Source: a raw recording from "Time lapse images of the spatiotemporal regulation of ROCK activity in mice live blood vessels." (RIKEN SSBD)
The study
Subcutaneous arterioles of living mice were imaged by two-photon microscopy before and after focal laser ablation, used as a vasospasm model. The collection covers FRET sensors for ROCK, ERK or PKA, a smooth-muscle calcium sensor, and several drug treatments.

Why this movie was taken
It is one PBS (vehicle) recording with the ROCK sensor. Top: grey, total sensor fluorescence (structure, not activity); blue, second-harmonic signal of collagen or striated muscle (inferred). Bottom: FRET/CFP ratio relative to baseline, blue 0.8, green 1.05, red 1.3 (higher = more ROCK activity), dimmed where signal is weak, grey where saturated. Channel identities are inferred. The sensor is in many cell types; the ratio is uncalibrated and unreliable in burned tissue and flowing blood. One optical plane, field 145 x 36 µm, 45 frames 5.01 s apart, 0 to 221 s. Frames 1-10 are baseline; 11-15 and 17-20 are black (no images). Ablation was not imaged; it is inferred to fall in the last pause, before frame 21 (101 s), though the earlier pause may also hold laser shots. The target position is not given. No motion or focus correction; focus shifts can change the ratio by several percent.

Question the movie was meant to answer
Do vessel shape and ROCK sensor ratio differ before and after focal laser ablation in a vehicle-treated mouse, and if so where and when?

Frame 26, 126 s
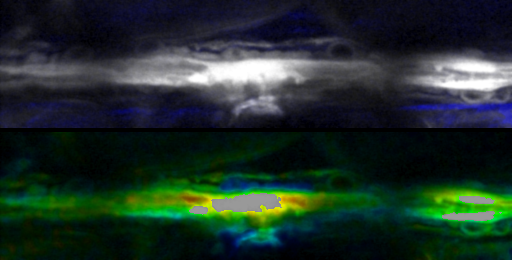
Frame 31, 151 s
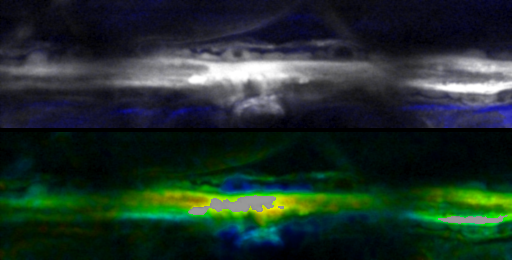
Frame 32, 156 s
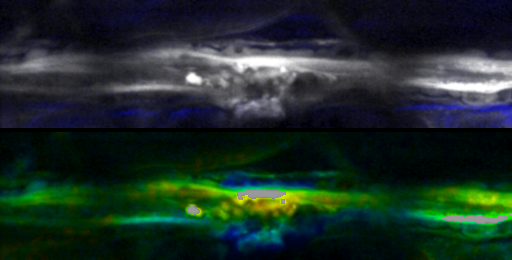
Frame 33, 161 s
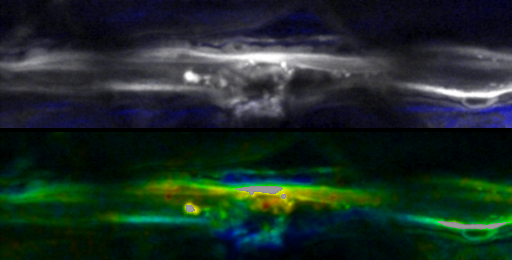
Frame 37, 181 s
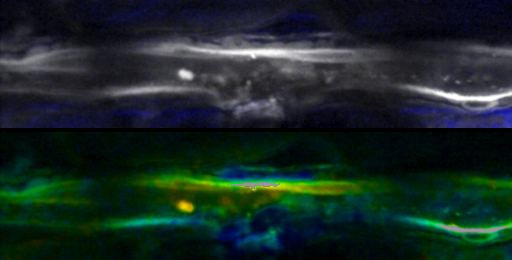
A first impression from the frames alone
Spasm ends by sudden, stepwise reopening rather than slow relaxation. The core stays 7-8 µm wide to 151 s, then splits beside the injury within one 5 s interval, and the oval-cell segment opens by the next frame while nearby collagen barely moves. Gradual widening follows. In collapsed vessels, opening can occur once pressure exceeds a threshold, so by inference a plug gave way or a collapsed lumen popped open before the muscle fully relaxed. An unrecorded laser shot or a bubble is not excluded.

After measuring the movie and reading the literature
Spasm-shut artery stretches can reopen suddenly
After a laser injury made a small mouse artery clamp shut, one stretch of its channel opened within a single 5-second interval and another in the next, before slow widening; 3 of 6 vessels examined showed an opening this sudden, one of them only as a small local bulge.

What cannot be tested comes first: no pressure, depth imaging, labelled blood or laser log exists, so why the vessel opened is inference. What is seen is when and where.

After the injury this arteriole is clamped down: its walls, 21-26 um apart at baseline, meet in a bright core. For ten frames the core changes little. Between 151 and 156 s the left stretch and injury site split open; between 156 and 161 s the right stretch, beside the oval cell, does the same. In these intervals 19 and then 14 of 32 image blocks change by more than 2.5 times their usual amount, against a baseline maximum of 1.9, and each step spares the other end of the field. Walls 5-6 um apart become 9-10 um apart in one interval, then take nearly a minute to reach 13-15 um. The right segment had widened slightly beforehand, and the stretch between opens last and gradually. The 7-8 um of the first account is folded wall, and surrounding tissue does move, by 0.3-0.7 um outward as each segment opens. That fits inflation from within.

Counting all six vessels, a single-interval opening occurs in 3, of which 2 involve a large segment and 1 a local bulge. One more, 191220_2a_re, opens one side over two or three intervals. One widens gradually and one, a jittery recording, shows no step. Separate segments opening suddenly at different times is a 2-of-6 finding: here, 5 s apart, and in 191212_5b, 45 s apart. In the latter, segments later narrow again, so opening is not always final.

A mechanical threshold is the best reading: a closed, contracted arteriole should reopen abruptly once pressure outweighs wall tension. The nearest paper opened, a review citing Burton 1951, describes this valve-like transition for vascular beds. A plug at the injury giving way is a serious rival, since debris leaves the wall at the moment of opening. The ROCK sensor does not decide: display hue hardly shifts on the left, but moves towards lower ratio on the right at the opening itself, while the cells in the plane change too.

Each image is a single optical plane, not a projection or average. Smoothing and saturation may hide a narrow gap but would not make a step confined to half the field; an open lumen outside the plane is not excluded. The record does not mention reopening, and the source paper was not found. The principle is old; what remains new, as far as these searches reach, is watching neighbouring stretches of one injured living arteriole open in turn.

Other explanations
(1) A wall plug or endothelial adhesion at the injury tears and releases pressure: about 22% as main trigger. For: a bright clump and stringy debris in the lumen separate from the upper wall at frame 32. Against: the right segment opens one frame later with the stretch between still closed in this plane. May coexist with the best explanation. 
(2) Focus or stage shift, local roll, or a lumen already open outside the plane: about 10%. Against: each step affects part of the field while the rest changes at its usual level; the debris spot moves only 0.3 px vertically at frame 32, though 1.4 px horizontally. Not excluded, because there is one plane. 
(3) Unlogged laser shot or gas bubble: about 3%. Against: the gap persists and widens for a minute and a similar step recurs in 2 other movies. No log exists. 
(4) Smooth, fast relaxation sampled every 5 s: about 5% for the large steps here; it fits 200707_01 and could fit 191220_2a_re, which opens over 10-15 s.

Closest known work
Nearest opened: PMC12941644 (matching passages), a review of critical closing pressure citing Burton 1951. Same: muscular arterioles close and reopen by a threshold, valve-like transition, and beds reopen one after another. Left as new: direct images of neighbouring segments of one living arteriole opening at different times after focal injury (2 of 6 vessels). 
PMC6180453 (opened): critical closing pressures at arterioles, but flow limitation likely 'without true collapse'; differs from the closed lumen seen here. 
PMC8395146 (searched for reopening words, no match): pial microvasospasm and leukocyte plugging; no reopening dynamics found. 
Abstract openings only, not opened: PMC11406265, PMC7077429, PMC3665593, PMC3908953; no stepwise reopening in the text shown.

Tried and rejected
Repeated or spliced frames: none around the step. Whole-field focus or stage jump: not supported, given the half-field pattern. 'Collagen barely moves': replaced by a small synchronous outward step. 'Muscle signal still high when the lumen opened': withdrawn, because the right region shows a hue drop at the opening. The automated gap width gives zeros or erratic values at columns that visibly open, so its nulls are not counted and its single values are weak, including the 191212_5b re-narrowing, although frames 25 and 35-37 also look narrower. Outer-layer tracking on the top strip is unreliable outside about frames 24-35. Jitter makes absence in 200617 weak evidence. The frame-24 event in 200707_01 spans the field width and was not counted. Data processing: one optical plane rather than a projection, no time averaging; spatial smoothing, gamma and saturation can blur or hide a narrow gap before opening but act equally on every frame and cannot make a half-field step. No ratio test around the openings in other movies was run, as the call allowance was nearly spent.

